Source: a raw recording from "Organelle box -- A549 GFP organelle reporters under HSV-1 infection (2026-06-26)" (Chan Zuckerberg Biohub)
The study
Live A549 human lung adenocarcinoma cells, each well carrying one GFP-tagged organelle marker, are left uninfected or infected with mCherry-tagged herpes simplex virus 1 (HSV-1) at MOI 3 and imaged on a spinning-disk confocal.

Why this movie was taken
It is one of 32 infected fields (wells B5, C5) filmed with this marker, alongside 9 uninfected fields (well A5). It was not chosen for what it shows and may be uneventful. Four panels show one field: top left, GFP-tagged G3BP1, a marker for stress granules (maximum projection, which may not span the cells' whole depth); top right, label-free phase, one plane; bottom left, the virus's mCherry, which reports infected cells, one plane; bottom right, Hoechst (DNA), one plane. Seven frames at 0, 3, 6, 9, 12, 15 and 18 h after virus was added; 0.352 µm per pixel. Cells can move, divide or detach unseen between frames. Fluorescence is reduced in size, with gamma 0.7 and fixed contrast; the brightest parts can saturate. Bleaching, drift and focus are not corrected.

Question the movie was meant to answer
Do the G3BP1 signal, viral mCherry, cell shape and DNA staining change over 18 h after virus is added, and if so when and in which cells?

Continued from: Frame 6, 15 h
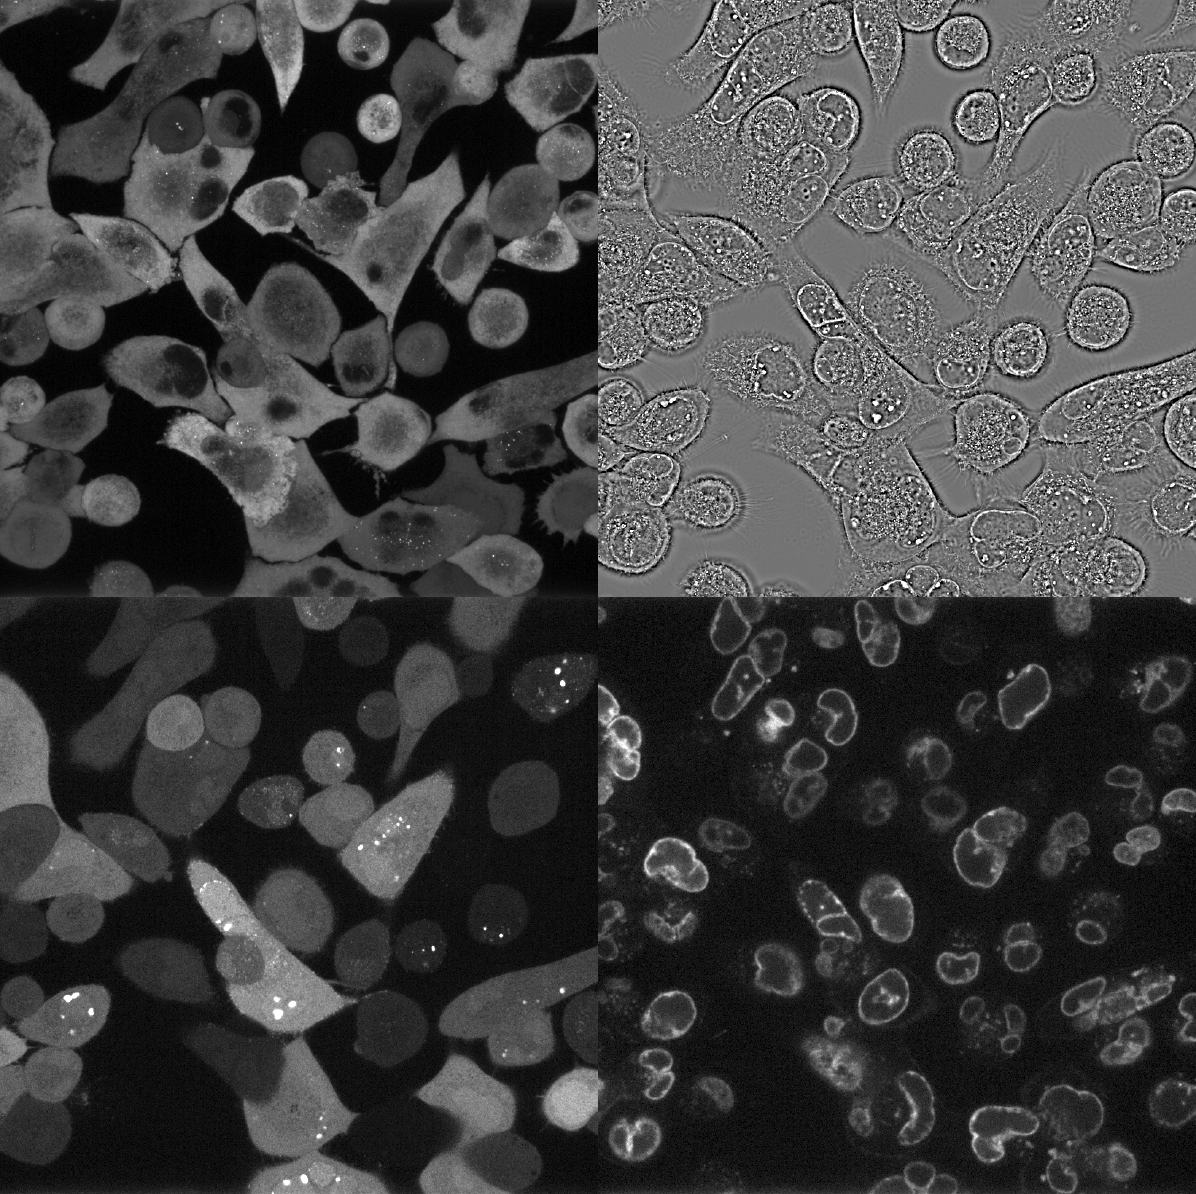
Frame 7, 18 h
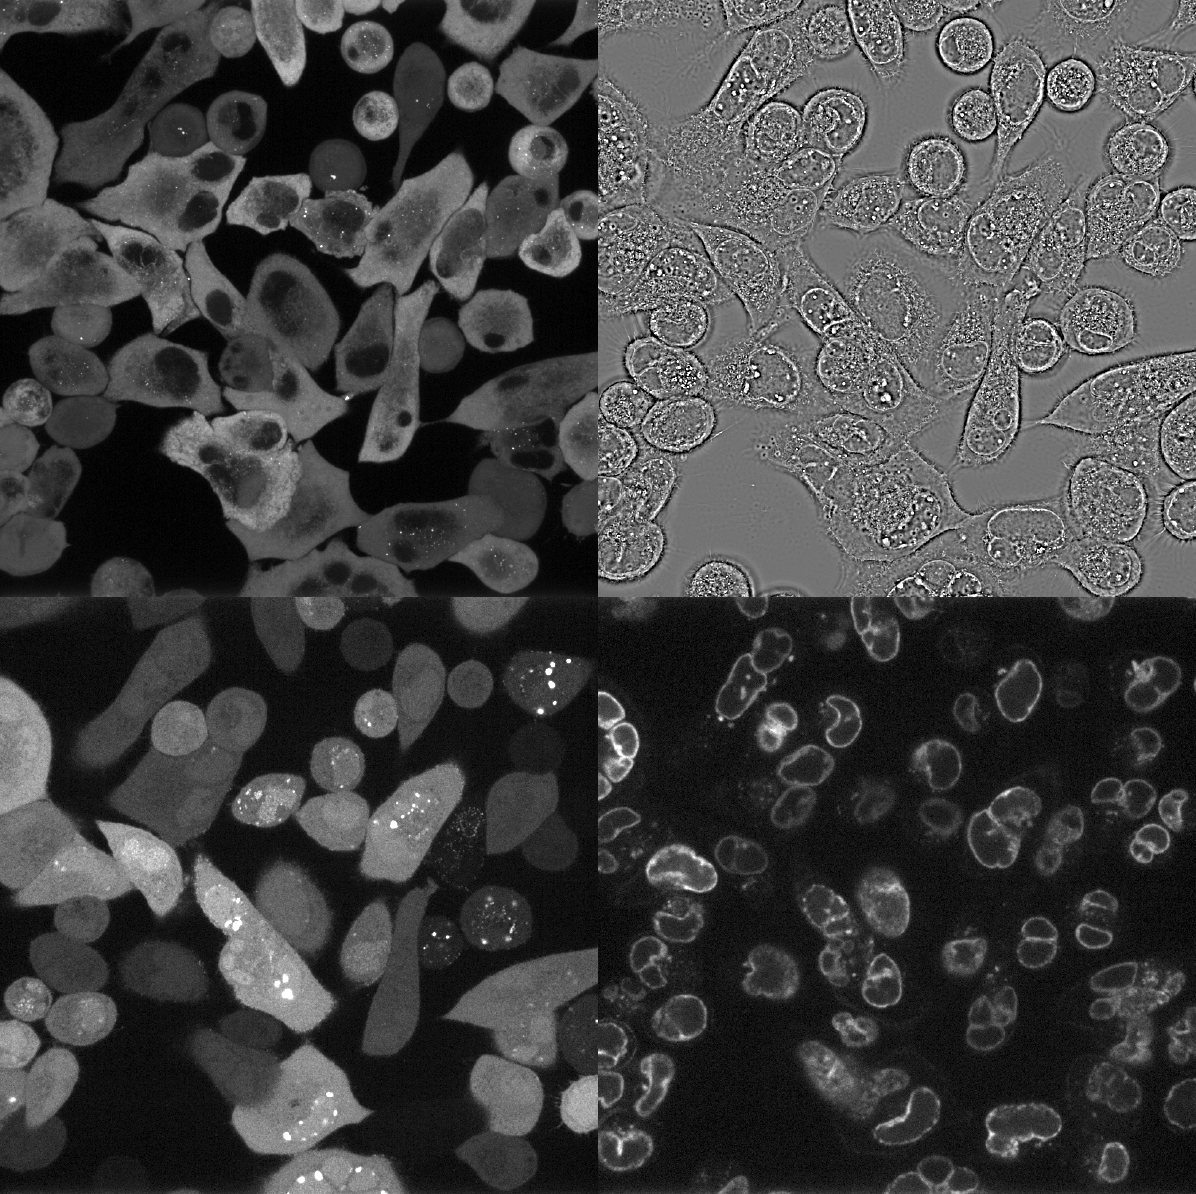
Infection is now deepening within cells more than spreading to new ones. Late starters still accelerate: a lens-shaped cell beside the left-hand cluster has brightened more than fourfold, and the small oval cell near the centre has gained many puncta. In these and at least one other cell, mCherry also looks finely granular over the nucleus, possibly virion proteins assembling if the reporter is a structural fusion. The oval body against the spindle cell now nearly matches its mCherry but keeps its own dimmer G3BP1 level and outline. Free mixing of cytoplasm should have evened out both proteins, so its own viral expression is likelier than fusion.

Two cells right of centre show mCherry puncta over little diffuse signal. Both have rimmed nuclei, and a third cell nearby has fine puncta clustered over its nucleus, so productive infection with a punctate viral product is likelier than uptake of virus or debris alone.

G3BP1 stays mostly diffuse. Small foci persist in the mCherry-poor, rim-nucleated cell near the bottom and in several positive cells, without growing into large granules, so suppression appears incomplete.

Rimmed DNA persists. A rounded, weakly positive cell has probably elongated, and most cells remain present, so widespread lysis is not evident by 18 h.

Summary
G3BP1 normally stays dissolved in the cytoplasm; in other systems, it condenses with mRNAs when translation initiation stalls. HSV-1 can provoke this response and counter it: wild-type strains usually show no stress-granule accumulation, whereas vhs-defective ones do (PMC4810271). At 0 h these A549 cells were nearly confluent, G3BP1 was diffuse and mCherry was absent. By 3 h one cell had clear foci and others were rounding. At 6 h, foci marked more cells and gaps had widened, while viral expression was detectable in about ten cells. Some nuclei already had DNA thinned to a rim around a dim interior, as expected when replication compartments displace chromatin. From 9 to 15 h mCherry spread to nearly all cells, rimmed nuclei multiplied, and some rounded cells re-spread. Foci remained uncommon and mostly separate from strong mCherry until 15 h, when small ones appeared in some positive cells and in a mCherry-poor cell with a rimmed nucleus. By 18 h mCherry was stronger and puncta more numerous, but large stress granules had not become widespread and most cells remained. This fits incomplete viral suppression of condensation, though the movie does not demonstrate the mechanism.

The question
Largely answered. mCherry is faint in about ten cells at 6 h, covers nearly half the cell area at 9 h, over four fifths at 12 h and almost all by 15 h, then strengthens. Rimmed nuclei rise from none at 0 h to about a tenth at 6 h, a third at 9 h and over half at 15–18 h, sometimes before mCherry is detectable. Retraction begins by 3 h and is fastest from 6 to 9 h; cover falls from 91% to 71%, then nearly plateaus although single cells re-spread. It does not track mCherry cell by cell. G3BP1 forms foci in a minority, mainly mCherry-poor cells at 6–9 h, with small foci in some positive cells later. Three uninfected fields show spreading to greater cover and essentially no foci-filled cells, while two other infected fields repeat the retraction, rimming and foci, with foci persisting to 18 h. Dividing cells are frequent in the uninfected fields from 6 h; none is seen here. Infection of the well therefore probably drives these changes, though the uninfected well began sparser and three-hour gaps limit tracking.

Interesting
1. Diffuse G3BP1 dims by about a fifth between 0 and 6 h and over a third by 18 h, while typical levels in uninfected fields stay nearly steady. Viral shutoff could cause this; bleaching alone is unlikely, unless new synthesis in uninfected cells masks it. Confidence in dimming is high, in cause low. Compare vhs-deficient infection at matched density, with immunoblotting for G3BP1.

2. One spread cell has a rimmed nucleus from 9 h, forms dozens of G3BP1 foci at 15 h and stays almost mCherry-negative. Stalled translation could both form the foci and limit the reporter, or the reporter may simply be poorly expressed. Confidence in the pattern is high, in cause low. Stain for ICP4, ICP8 and phosphorylated eIF2α, and measure translation by puromycin labelling.

3. The oval body against the spindle cell is mCherry-poor at 9 h, intermediate at 15 h and nearly matched at 18 h, yet keeps a dimmer G3BP1 level. A later-infected neighbour, overlapping or engulfed, fits better than fusion. Confidence in the rise is high, in a separate cell moderate. Image a membrane marker in 3D every few minutes, and mix differently labelled cells to test cytoplasmic exchange.

